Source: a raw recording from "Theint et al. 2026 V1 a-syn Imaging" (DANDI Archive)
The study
The authors inject primary visual cortex (V1) of Thy1-jRGECO1a mice with alpha-synuclein pre-formed fibrils, which seed aggregates like those of Lewy body dementias, or with a control solution, and image the awake mice through a cranial window over the following months.

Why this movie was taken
It is one of many recordings of spontaneous and visually evoked activity, not chosen for what it shows. The mouse is awake, head-fixed, 1 month after injection; the file does not say which injection it got. Two-photon imaging of upper layers of V1. Left: fluorescence of the red calcium indicator jRGECO1a, brighter when neurons and their processes fire; it does not report aggregates. Right: same field, rise above each pixel's 30th percentile (dF/F), black 0% to white +67%; faint flickering grain is photon noise. By protocol, gratings drifting in one of 8 directions were shown to the opposite eye for 1 s, with 3 s of gray between; onset times and directions are not in the file. The clip is a 59.6 s excerpt, 0.4 s per frame (4 raw frames averaged at 10 Hz), 1.1 µm per pixel. Frames are rigidly aligned; motion in depth remains and bleaching is not corrected.

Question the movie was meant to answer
Which parts of the field change in calcium signal while gratings are shown, when, and how often?

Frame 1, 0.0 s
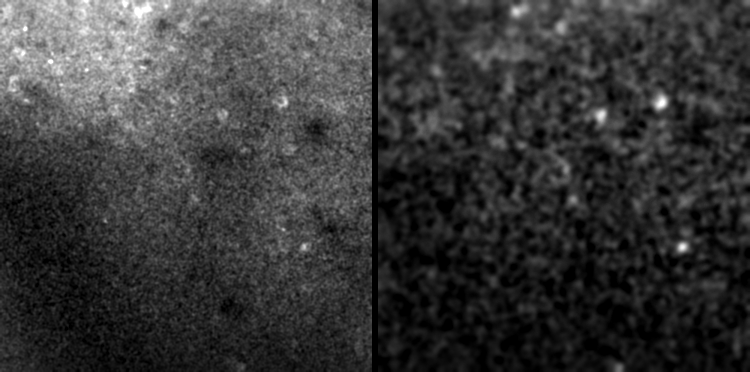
The tissue is the upper layers of primary visual cortex in an awake mouse, where excitatory neurons carrying Thy1-driven jRGECO1a sit in a mesh of dendrites and axons, the neuropil. When a neuron spikes, calcium enters through voltage-gated channels and the indicator brightens; in Thy1-jRGECO1a lines it halves within about 0.1 to 0.2 s after the last response (PMC6181368), so brightness that lasts implies continued firing. In mouse V1 generally, each neuron prefers certain grating directions, and running or arousal can raise activity across the population. The recording asks which cells respond, and how reliably, one month after an injection that may or may not have seeded alpha-synuclein.

At this moment a few cells fire on top of a moderate, widespread neuropil rise. Three compact spots of soma size, well separated, stand clearly above their own baseline; one matches a ring-shaped cell body, the ring arising because the indicator carries a nuclear export signal. The neuropil is about 10% above baseline, most (about 14%) in the brighter-baseline corner and the tissue beside it, so many cells may share some drive. That corner's high resting fluorescence probably reflects expression or optical access rather than more firing, and the dark patches are probably vessels. Its tiny steady puncta could be indicator trapped in lysosomes, as reported in these lines (PMC6181368), and cannot be read as aggregates. One frame cannot tell whether a grating is on.

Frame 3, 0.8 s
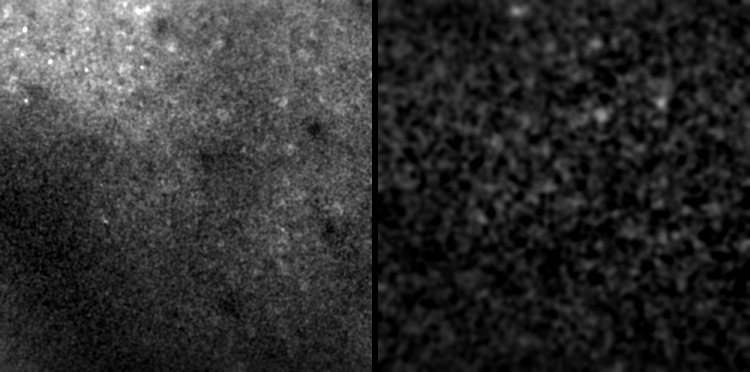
The few active neurons dim and no new group takes over, while the neuropil falls slowly from about 10% to 7% above baseline, so the network becomes quieter. The cells differ in timing. The middle soma weakens only gradually over 0.8 s; this indicator decays faster than that after the last spike, so the cell probably keeps firing at a falling rate. The lowest is already gone at 0.4 s, as expected of a short burst. The ring-shaped soma nearly vanishes at 0.4 s, then partly returns, which would fit renewed spiking. A fourth spot, at the edge of the bright corner, peaks at 0.4 s and weakens by 0.8 s, fitting a separate burst.

The ring outline also fades in the fluorescence image, but a resting soma is faint with this indicator, so that is what falling calcium should look like. The fixed structures stay aligned and show no marked change of focus, so a large depth shift is unlikely, although a small one could still alter a single soma. The gradual, field-wide decline does not look like the onset of a grating response.

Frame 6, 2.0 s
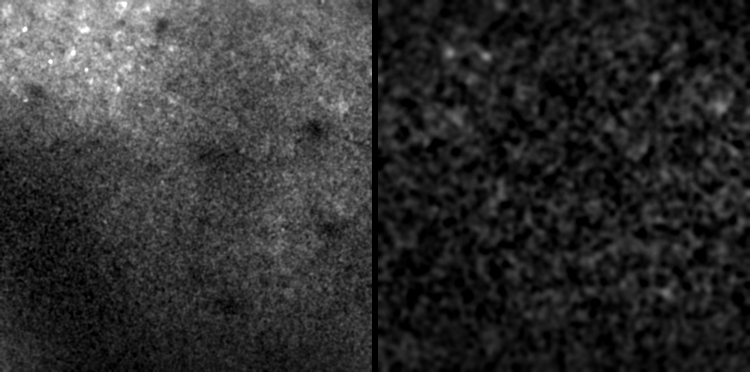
The network stays in sparse, asynchronous firing, with activity passing from one small group of sites to another. The two spots still active at 0.8 s fade by 1.2 s, the one at the edge of the bright corner is lost too, and new ones light up in turn. Inside that corner one compact site is raised at 1.2 and 1.6 s, a second peaks at 1.6 s and is fading at 2.0 s, and a third appears only at 2.0 s. These staggered, sub-second rises fit separate brief bursts better than a shared visual drive. A site above the far-side vessel-like patch is steadier, raised from 1.2 to 2.0 s.

At the far edge of the field, a more diffuse patch builds through 1.6 and 2.0 s. It is probably a cell with nearby dendrites, beginning to fire.

The neuropil, which had been sinking, turns up slightly across the whole field, by about 2%, and is highest at 2.0 s. That is weak for a population response, but it coincides with the far-edge activity, so a small shared input cannot be excluded. No clear change of focus accompanies it.

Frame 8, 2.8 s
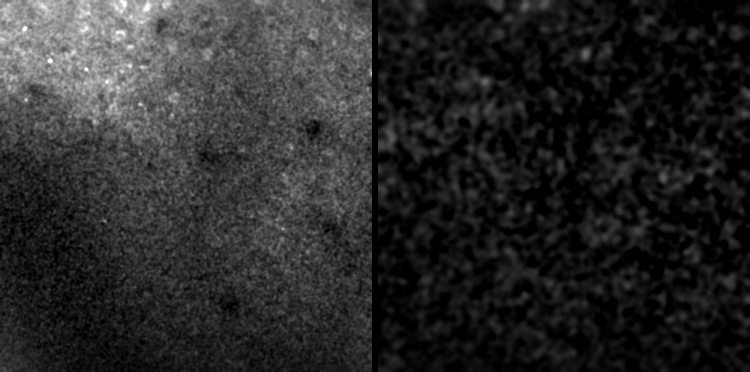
The network stays in sparse, rapidly changing firing and ends this interval quieter. The two corner sites and the diffuse patch opposite are back near baseline by 2.4 s. The patch therefore lasted under a second and did not grow into a wider neuropil response; the slight neuropil rise of 2.0 s subsides with it, from about 7.5% to 4% above baseline.

The best-supported new event is one compact site in the tissue beyond the central dark patch. It rises within one frame at 2.4 s and remains, dimmer, in the same place at 2.8 s, as expected when a neuron or dendrite fires a brief burst and then clears calcium. Two other spots at 2.4 s, toward the top of the field, are gone at 2.8 s, when a separate soma-sized one appears nearby.

Those single-frame spots are less certain, because each is only modestly above photon noise. Field-wide focus looks steady, so the lower neuropil signal is better explained by falling activity than by movement in depth. No coordinated, grating-like response is visible.

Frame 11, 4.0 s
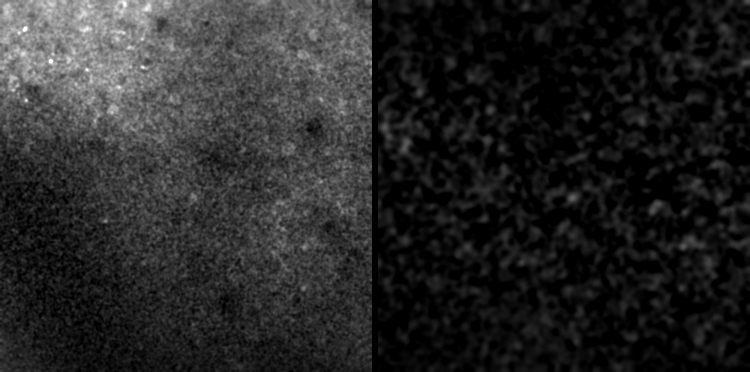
The network keeps up its sparse firing, and two of the neurons that were active at the start fire again. The ring-shaped soma above the vessel-like dark patch on the far side rises at 3.2 s, is still raised at 3.6 s, and is gone by 4.0 s, fitting a short burst. The lowest of the original three, beside the lower far-side vessel-like patch, relights at 3.6 s for one frame. A spot that recurs in exactly the same soma is better evidence of firing than one that appears once. At 3.6 s a compact site just below the central dark patch also appears and holds at 4.0 s. That persistence, with a matching bright spot in the fluorescence image, argues against photon noise. Other spots last a single frame or, like one soma-sized spot on the far side, appear only at 4.0 s, and remain less certain.

Different ring-shaped somata become visible as they fire and then fade into the background, while field-wide focus stays steady, so depth movement is not needed to explain them.

Active sites stay scattered and staggered, and the neuropil ends slightly lower, so more than a second passes without a clear population response. Weak, sparse tuning to a grating cannot be excluded.

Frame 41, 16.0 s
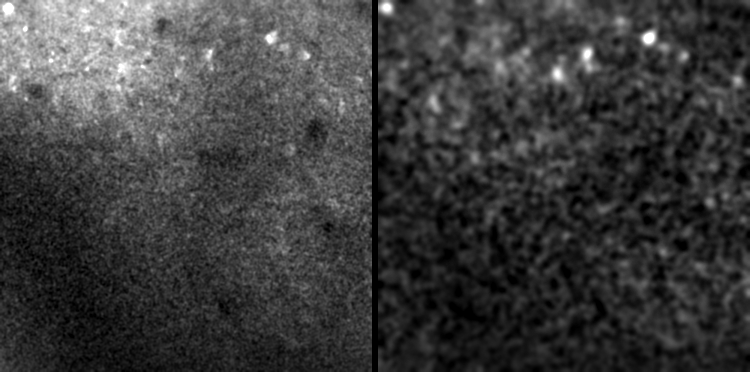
The network moves from scattered firing into broad, repeated activations, then a sustained active state. The neuropil rises across the field at 5.6 and 9.6 s, about 13% above baseline each time, and falls steeply within 0.8 s. A third broad rise comes at 13.6 s, so the spacing is 4 s, the length of the stimulus cycle, which makes shared visual input likely. A pair of touching somata above the central dark patch joins at 5.6 s, and a corner soma bursts strongly at 9.6 s. Not everything keeps this rhythm: a cell at the corner's lower border fires at 7.2 to 7.6 s, and the field also rises at 11.6 s.

At 12.0 s two ring-shaped somata near the centre are bright. A touching neighbour joins one at 12.4 s and outlasts it; the other fades, then fires again at 14.0 and 14.4 s. A soma at the far edge stays bright from 13.6 to 14.4 s, probably a sustained spike train, and one near the top fires hard at 14.8 and 15.2 s.

After 13.6 s the neuropil no longer returns to baseline, and by 16.0 s several sites in and beside the bright corner are active. Steady puncta there dim at the same time, suggesting a small depth shift. A running bout could cause both, since locomotion strengthens visual responses in V1 (PMC5030095), but running was not recorded here.

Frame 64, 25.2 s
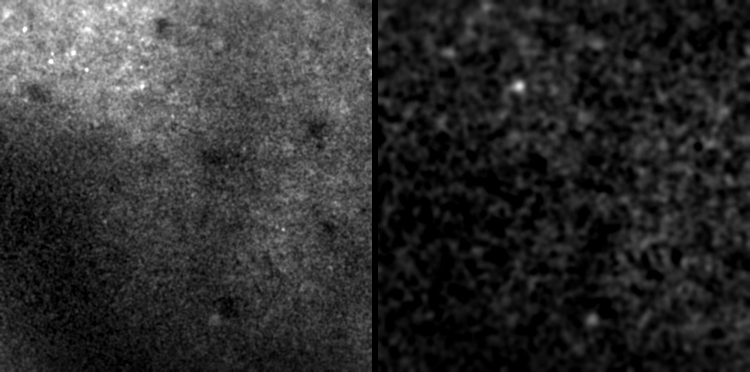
The active state reaches its peak and then collapses. At 17.6 s, 4 s after the 13.6 s rise, the neuropil climbs to about 15% above baseline, the strongest level so far, with corner somata bright. A far-upper-corner soma flares at 18.0 s, as the field is falling; by 18.4 s the field has lost more than half of that signal. Two somata on either side of the lower far-side vessel-like patch light at 19.6 s, and the lower one, already active at 0.0 and 3.6 s, stays raised to 20.8 s, so it fires when the shared signal is low. By 22.8 s the network is almost silent.

Before that lull, two neighbouring sites beyond the bright corner are active together. One dominates at 21.2 s and the other, the soma that fired hard at 14.8 s, at 21.6 s. After it, a site at the corner's edge bursts at 23.2 and 23.6 s. A second one just below it starts at 23.6 s, dims by 24.8 s and brightens again at 25.2 s, which would fit renewed spiking.

The neuropil rises weakly at 21.6 s and is climbing again at 25.2 s. With 5.6, 9.6, 13.6 and 17.6 s, these keep a 4 s rhythm, so recurring grating input is now the likeliest cause. The steady puncta recover after about 19 s, as expected if the movement that shifted focus had ended.

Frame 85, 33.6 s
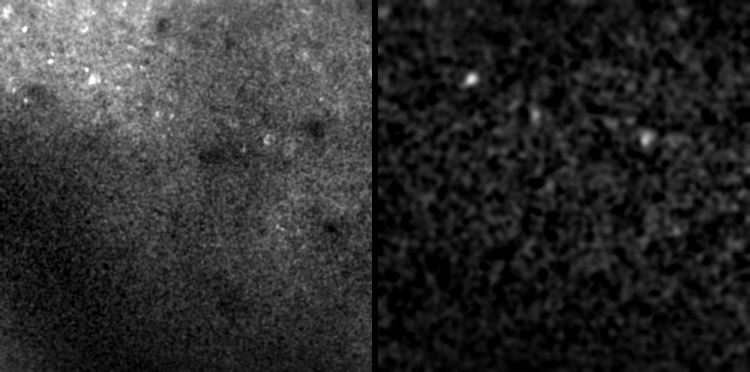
The network goes through a strong shared activation, near-complete silence, and two weaker shared rises, while other cells fire in between. At 25.6 s the neuropil is about 12% above baseline and the far-edge soma lights, brightening further at 26.0 s as two somata low in the field join it. All of this is nearly gone by 26.4 s, and 26.8 s is the quietest moment so far. So steep a fall is within the reach of this fast indicator and does not require movement.

A soma at the outer end of the bright corner bursts at 28.8 s. The far-edge soma joins again at 29.2 s, just before the neuropil rises at 29.6 and 30.0 s, and the field is back near baseline by 30.4 s. The next rise is at 33.6 s, joined by one corner site and by the ring-shaped soma beside the central vessel-like patch that fired at 12.0 and 14.4 s. The rises stay 4 s apart, which strengthens the case for grating-driven input, and cells join some cycles but not others, as tuned neurons would.

Other firing falls between these rises. Sites at the far upper edge, near the top and at the corner's lower border flare at 29.6, 31.6 and 32.0 s. The soma beside the lower far-side vessel-like patch fires its strongest burst yet at 32.4 s, during only a faint neuropil rise.

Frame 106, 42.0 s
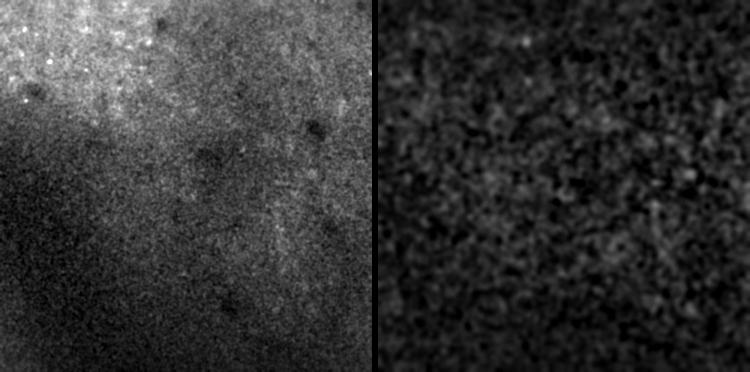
The network falls quiet between weak shared rises, while one neuron fires strongly out of step with them. The soma beside the lower vessel-like patch on the far side bursts at 35.2 and 35.6 s, and an adjacent one brightens at 36.0 s. With its bursts at 3.6, 19.6 and 32.4 s, that cell repeatedly fires 2 s or more after a broad rise, so it may prefer the gray interval or respond to something other than the shared input.

The neuropil rises weakly at 37.6 s, keeping the 4 s spacing, and drops to near baseline at 38.4 s, although one site at the bright corner's upper edge stays active through that fall, so its firing is not tied to the shared signal. By 38.8 s the field is almost silent.

The neuropil then steps up at 40.4 s, holds a low plateau, and peaks at 42.0 s, within a frame of the expected cycle time. At 40.4 s the same soma beside the lower vessel-like patch lights again and a nearby one joins at 40.8 s; both are quiet by 41.6 s. The plateau starts too early to belong to that cycle's grating, and this indicator decays too fast for slow calcium clearance to produce it. Spontaneous activity or arousal before the visual response is a better guess. Thin, dendrite-like structures stand out faintly at 42.0 s, probably dendrites active with the neuropil.

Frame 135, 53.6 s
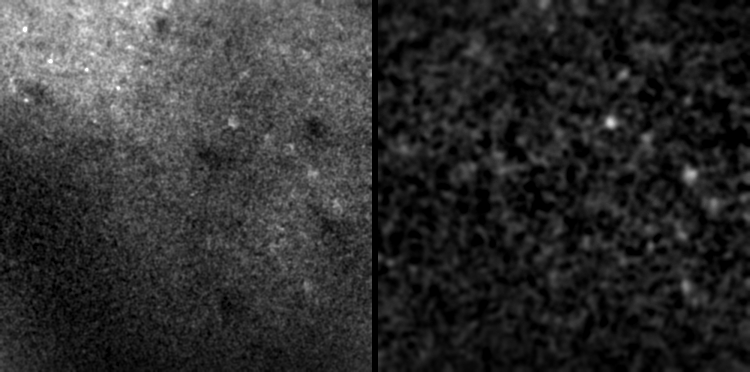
The network repeats its cycle of shared rises and near-silence, and different neurons join different cycles. At 45.2 to 46.0 s the neuropil rises again, and the far-edge soma flares as strongly as it did at 13.6 s, staying bright for two frames before dimming at 46.4 s; an outer-corner soma is also raised. That cell joined at 13.6, 25.6, 29.2 and now 45.6 s and skipped the rises between, as expected of a neuron tuned to some grating directions.

The neuropil is modestly raised at 49.6 s, with a local patch of activity near the top still visible at 50.0 s. By 50.4 s both have subsided. A soma at the far upper corner is bright at 51.2 s and fades through 52.0 s, during only a weak neuropil rise, so it probably fired separately.

After near-silence at 52.8 and 53.2 s, the neuropil and a scattered group of somata rise within one frame at 53.6 s. Two stand out: one above the central dark patch, and one below the far-side vessel-like patch. The second was also raised at 21.6, more weakly at 37.6, and faintly at 42.0 s, so this neuron too responds repeatedly, to cycles the far-edge soma mostly skips. Rises at 45.6, 49.6 and 53.6 s keep the 4 s cycle, and focus stays steady, so recurring grating input remains the likeliest shared drive.

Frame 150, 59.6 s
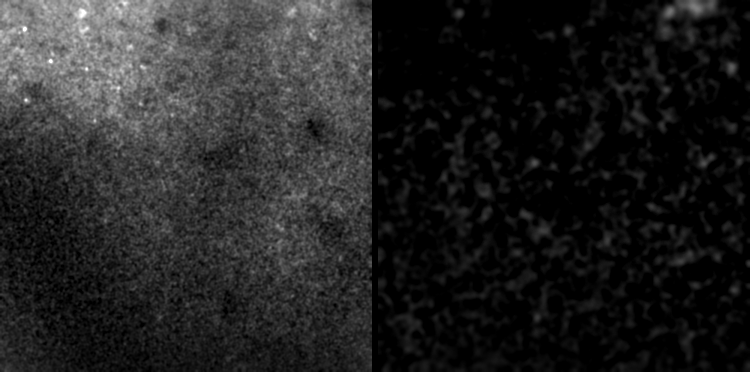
The network completes another cycle: the 53.6 s activity subsides, a stronger broad rise follows, then near-silence returns. The two leading somata of 53.6 s are still raised at 54.0 s, and the one above the central dark patch until 54.4 s, so they were real bursts and not one-frame flickers. The neuropil starts rising by 57.2 s, peaks at 57.6 s about 11% above baseline, and fades through 58.4 s, reaching near baseline by 59.2 s. The decline lasts longer than the indicator's own decay, so firing probably tapers off gradually.

The far-edge soma joins weakly at 57.6 and 58.0 s, while the two strongest somata of 53.6 s do not flare with this rise. A different grating direction could explain that, as could unreliable responses. A weaker site between the central and far-side vessel-like patches is raised at both peaks, so it may respond repeatedly.

Adjacent sites near the lower vessel-like patch light in turn at 55.6 and 56.0 s; the second, lingering to 57.2 s, is the soma that has repeatedly fired 2 to 3 s after a broad rise, and does so here again. As the field fades at 58.8 s, two more somata, one above the central dark patch and one low on the far side, light together.

At 59.6 s a diffuse patch at the field's edge is raised alone. It could be local neuropil activity or tissue shifting into view.

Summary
Excitatory V1 neurons admit calcium when they spike, so jRGECO1a brightens in active somata and in the neuropil, then dims quickly. At first (0–4 s) single cells fired scattered bursts over a sinking neuropil signal. Broad rises then recurred: strongly at 5.6 and 9.6 s, merging into a sustained active state from about 13.6 to 18 s that peaked at 17.6 s, and afterwards as separate rises divided by near-silence (26.8, 38.8, 59.2 s).

The rises come 4 s apart from about 2 to 57.6 s, one in each of 15 cycles, with a faster, weaker component at 2 s. A far-edge soma joins some cycles and skips others, flaring most at 13.6, 25.6 and 45.6 s. Other cells fire off this rhythm. Focus was steady for most of the clip; steady puncta dimmed at about 14–19 s, so a depth shift is likely there. The resting level sank a few percent over the first 20 s or so.

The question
Largely answered, short of knowing onsets. Two things change every 4 s: the neuropil, broadly, by about 4–15% above baseline, in all 15 cycles; and a subset of somata, in some. The strongest peaks are 5.6, 9.6, 13.6, 17.6, 25.6 and 57.6 s. The far-edge soma is the best candidate responder: clear near 13.6, 25.6, 29.6, 45.6 and 57.6 s, weaker near 2 s, and marginal near 9.6 and 41.6 s. Grating drive is likely: the 4 s component also appears clearly in two of three other grating recordings from this dataset and is absent from two made with a black screen, one in this mouse. Stray monitor light would add a similar amount everywhere, but the rises scale with tissue brightness. Stimulus-locked movement is unlikely, because focus does not follow the rises. In mouse V1 neuropil responds to gratings more reliably than single cells (PMC5519560), as here. Nothing identifies the injection.

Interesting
1. The pattern of which cells join which cycle repeats after 32 s, the length of eight 4 s trials. It holds across active sites even without the far-edge soma (13.6/45.6, 25.6/57.6 s), beating shuffled trial order, and recurs in two of three other grating recordings, though a weaker hint appears in one black-screen recording. Directions probably advanced in a fixed order. A 16 s repeat, expected for orientation tuning, is seen in the far-edge soma and in one that rose at 21.6, 37.6 and 53.6 s, but not across sites. Moderate confidence in the repeat, low in tuning. Test: align to the stimulus log over many cycles.

2. In the 14–18 s state the neuropil stayed raised between cycles just as steady puncta dimmed. Running could both move the brain and strengthen visual responses (PMC5030095); alternatively, the shift brought brighter tissue into focus. Low to moderate confidence. Test: record running and pupil, with a calcium-insensitive marker for depth.

3. The soma beside the lower far-side vessel fired seven of its eight bursts, such as 19.6, 35.6 and 56.0 s, about 2–3 s after a broad rise, when the rest of the field was usually quiet. It may be suppressed by gratings or prefer the gray interval; choosing one cell after the fact also favours chance. Low confidence. Test: average its activity around logged onsets, and compare the share of such cells between fibril- and control-injected mice.

